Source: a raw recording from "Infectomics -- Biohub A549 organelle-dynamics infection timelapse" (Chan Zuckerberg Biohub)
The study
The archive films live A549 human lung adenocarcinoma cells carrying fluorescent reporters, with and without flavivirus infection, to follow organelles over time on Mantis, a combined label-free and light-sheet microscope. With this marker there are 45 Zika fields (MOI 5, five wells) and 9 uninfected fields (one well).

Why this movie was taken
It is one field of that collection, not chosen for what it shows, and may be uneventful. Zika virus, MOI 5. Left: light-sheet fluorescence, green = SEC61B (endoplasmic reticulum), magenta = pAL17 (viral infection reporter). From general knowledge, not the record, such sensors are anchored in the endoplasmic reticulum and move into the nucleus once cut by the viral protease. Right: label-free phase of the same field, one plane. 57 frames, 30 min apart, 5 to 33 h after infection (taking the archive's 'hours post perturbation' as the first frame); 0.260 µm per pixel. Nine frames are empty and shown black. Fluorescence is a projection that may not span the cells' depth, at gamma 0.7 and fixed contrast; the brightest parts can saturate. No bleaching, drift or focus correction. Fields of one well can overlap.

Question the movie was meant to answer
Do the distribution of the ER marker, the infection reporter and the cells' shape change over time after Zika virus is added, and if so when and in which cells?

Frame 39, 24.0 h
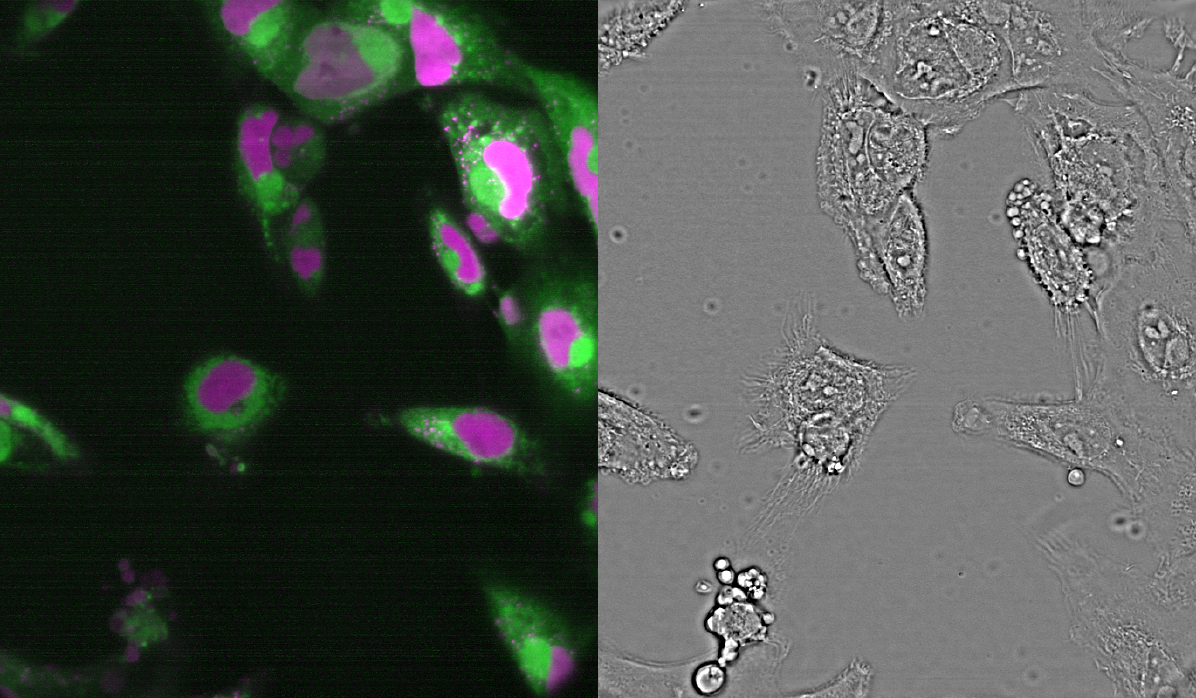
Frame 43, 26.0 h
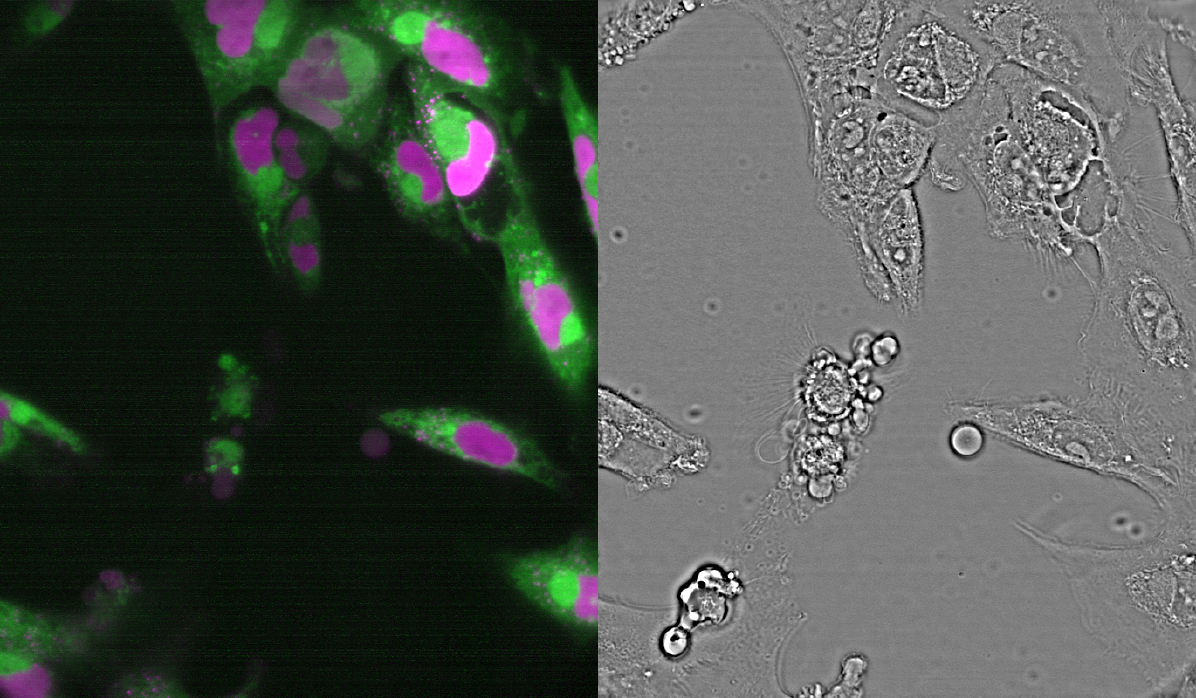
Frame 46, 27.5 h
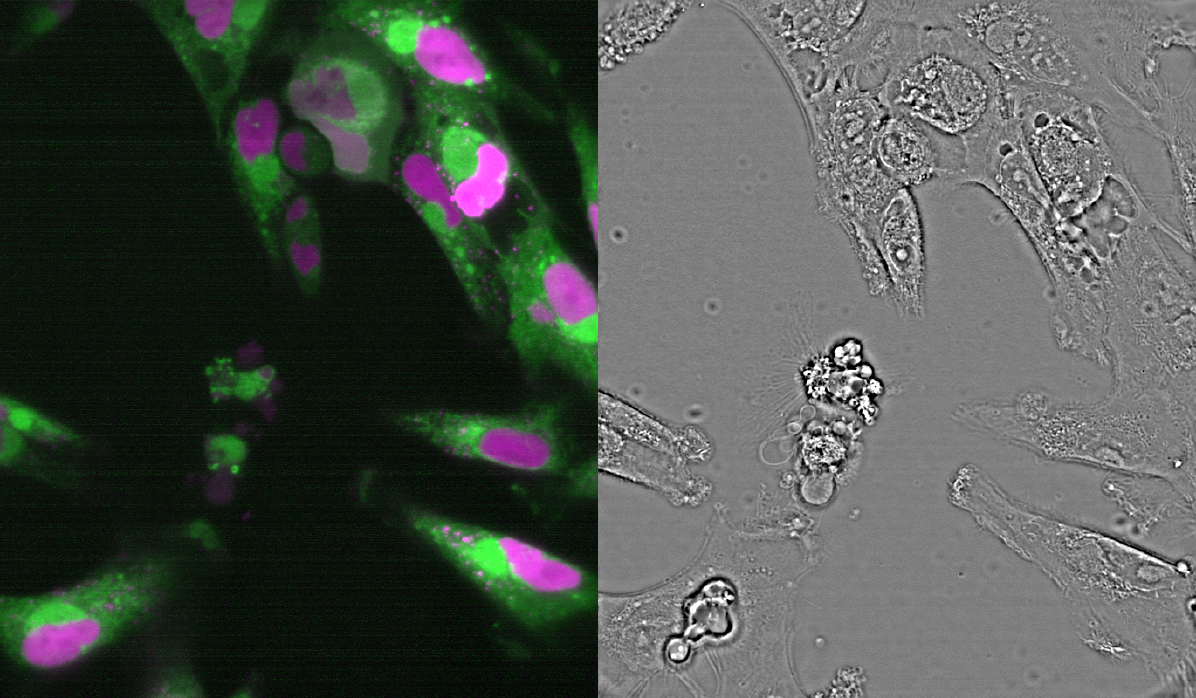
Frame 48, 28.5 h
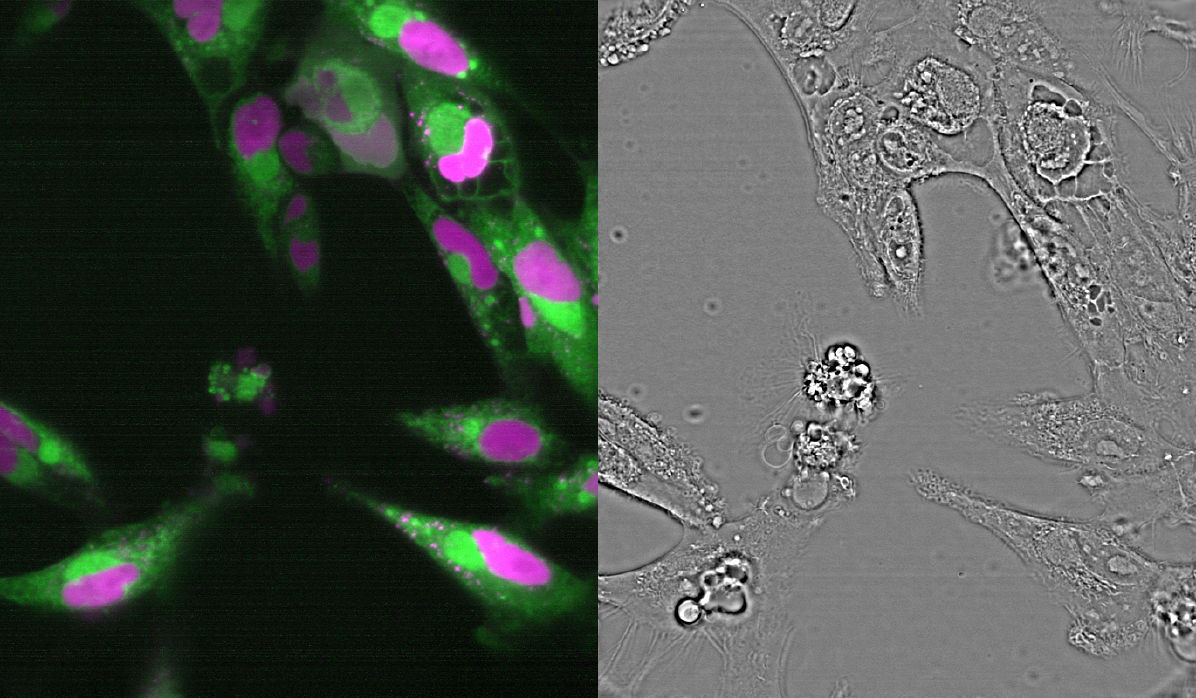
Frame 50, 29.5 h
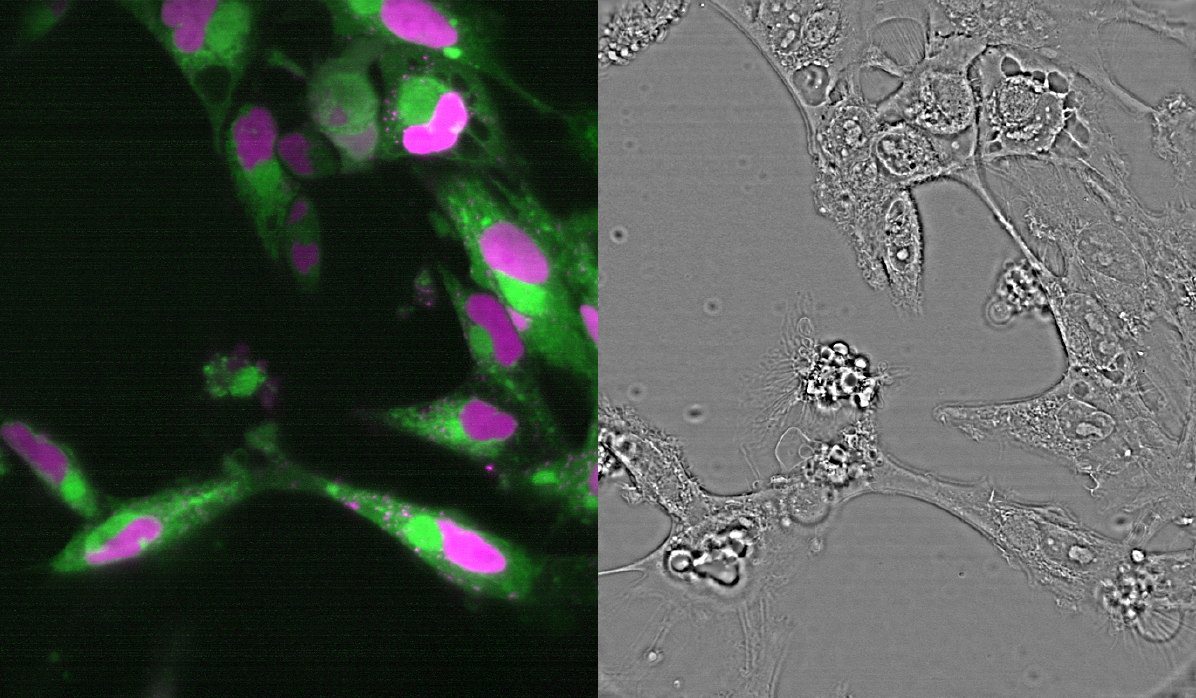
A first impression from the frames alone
A pAL17 body stays apart from the nucleus, with the SEC61B mass between the two by the end. Seen: lobes are drawn from this nucleus and return between 23.5 and 26 h. From 27.5 h a small pAL17 body stays separate. From 30.5 to 33 h the order along the cell axis is nucleus, SEC61B mass, small body. No division of this cell is seen. Inference: a growing or moving ER mass may pinch off or trap a nuclear lobe, making a micronucleus-like body without mitosis. The body retains pAL17, so if it is nuclear its envelope is probably sealed and able to import. I know of no description of this route for Zika, but novelty is not established.

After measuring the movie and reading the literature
Nuclear lobe seems to detach without cell division
In one Zika-infected cell a lobe of the nucleus appeared to be left behind when the nucleus moved away, became a small separate-looking body, and ended up beyond a clump of endoplasmic reticulum that had been on the opposite side when the lobe came off; without DNA staining or depth images, a hidden connection cannot be excluded.

This is one event in one cell, and the tests that would prove it (DNA, lamin, the z-stack) are not available. What is seen: at 23.5 h the nucleus carries a rounded lobe on its left, against a narrow neighbour. At 24.0 h the neighbour has pulled back, the nucleus has moved right, and a small body lies about 3 µm from where the lobe was. The gap is at the cytoplasmic pAL17 level (29-30 against a median of 30), where the lobe had been joined at 142. Green in the body (90) is closer to this nucleus (99) than to the neighbour's nucleus (44-69).

Several measurements weaken full detachment. At 24.5 h the join threshold is 54, above the cytoplasm median. The body touches the nucleus at 25.5-26.5 h and may rejoin. A thin tail points to the nucleus at 28.5-29.5 h. Later the line between them crosses the ER mass, where a thread could not be seen. The late green of the body (106-138) exceeds that of the nucleus (88-94). The fluorescence is a projection that may not span the cell, so a bridge could lie outside it, and a body above or below the cell could look as if inside; the 30 min interval hides the key step.

The late order nucleus, SEC61B mass, body (28.5-33 h) is confirmed. The proposed cause is not: at the first separation the mass was on the opposite side of the nucleus, 6.9-8.5 µm behind its centre (frames 38-40). Stretching as the neighbour retracted fits the timing but is inference. Whether the mass later prevented rejoining is untested. The body's pAL17 falls to 0.57 of the nucleus and later about equals it, which hints at import but could reflect thickness or focus.

The full sequence appeared in 0 of 3 other infected movies, from sampled frames. One of these shows a satellite budding beside an ER mass in a cell that then dies. In 1 of 2 uninfected movies a nucleus is notched and then shows an apparent satellite, separate in only two frames, with no ER mass. So virus is not shown to be needed, and no rate can be given.

Interphase nuclear budding has been filmed before (PMC3206950), and ER masses of this size are known for Zika (PMC10754076). The record has no paper. What is left as new is only this setting and the later position of the mass. DNA and lamin labels, the z-stack, and counts per cell-hour with controls would settle it.

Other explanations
1. Still one nucleus, joined by a bridge not seen in the projection: about 20-25%. For: tail at 48-50, contact at 42-44, frames 40 and 49-57 do not exclude a thread. Against: frame 39 gap at cytoplasm level (29-30), which does not exclude a very thin or out-of-range thread.
2. Fragment of the narrow neighbour: about 10%. For: at frame 39 only one of its two nuclei remains and another piece is left beside the crescent-nucleus cell. Against: that piece has green 63 and is gone at 40, while the body (green 90) lies at the lobe position and persists; but no other lobe remnant was searched for by lineage marking.
3. Pinching by the ER mass: about 5% for the first separation (0 of 1: mass on the wrong side); about 15% that it helped the final parting near 28 h.
4. Virus-specific effect: untested. An apparent similar event in 1 uninfected cell (2 frames, no DNA marker) speaks against a strict need for virus; rates were not compared.
5. Mitotic micronucleus: unlikely, as the attached lobe is seen first and no division was seen; a division before 15 h could have left the nucleus lobed.
6. Drift, saturation, display: unlikely. Body and nucleus are mostly unsaturated (median red up to 232), and they move relative to each other.

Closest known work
Nearest: PMC3206950 (opened, passages): interphase micronuclei by nuclear budding coupled to membrane blebbing, filmed live in COLO 320DM cells; it cites viral-protein nuclear herniations (HIV Vpr, reovirus sigma1s). Same: a nuclear piece separates outside mitosis, some with a thin stalk. Differs: lamin-negative buds in blebs, other cells, no flavivirus, no ER mass. Left as new: only the setting, one Zika-infected A549 cell, and the later position of the ER mass.
PMC10754076 (opened, passages): Zika concentrates ER in perinuclear compartments of 50-300 µm², matching the mass size here; nuclear fragments not mentioned in the passages read.
PMC9640912 (opened, passages): dengue live imaging with an ER-anchored, NLS-bearing protease reporter and ER expansion; no nuclear fragments in the passages read.
Abstract only, not opened: PMC13288479 (West Nile and Zika aggresomes, vesicles clustered on one side of the nucleus); PMC13761373 (nuclear blebs as plastic deformations).

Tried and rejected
Automatic search for small pAL17 bodies at five frames in four infected movies: finds the known body at frames 40, 51, 54 and 57 but not at 45 when it touches the nucleus; most of its hits are edge nuclei, dead-cell pieces or ER puncta, so it gives no rate and its negatives are weak. In uninfected cells nuclei are pAL17-poor, so the same search cannot run; nuclei were judged by SEC61B exclusion and rim. Phase does not show the body clearly, so phase gives no support. Searches for Zika with micronuclei or nuclear deformation listed no direct match. After the request to recheck, no tool call was left, so no new measurement was made; earlier outputs were re-read.

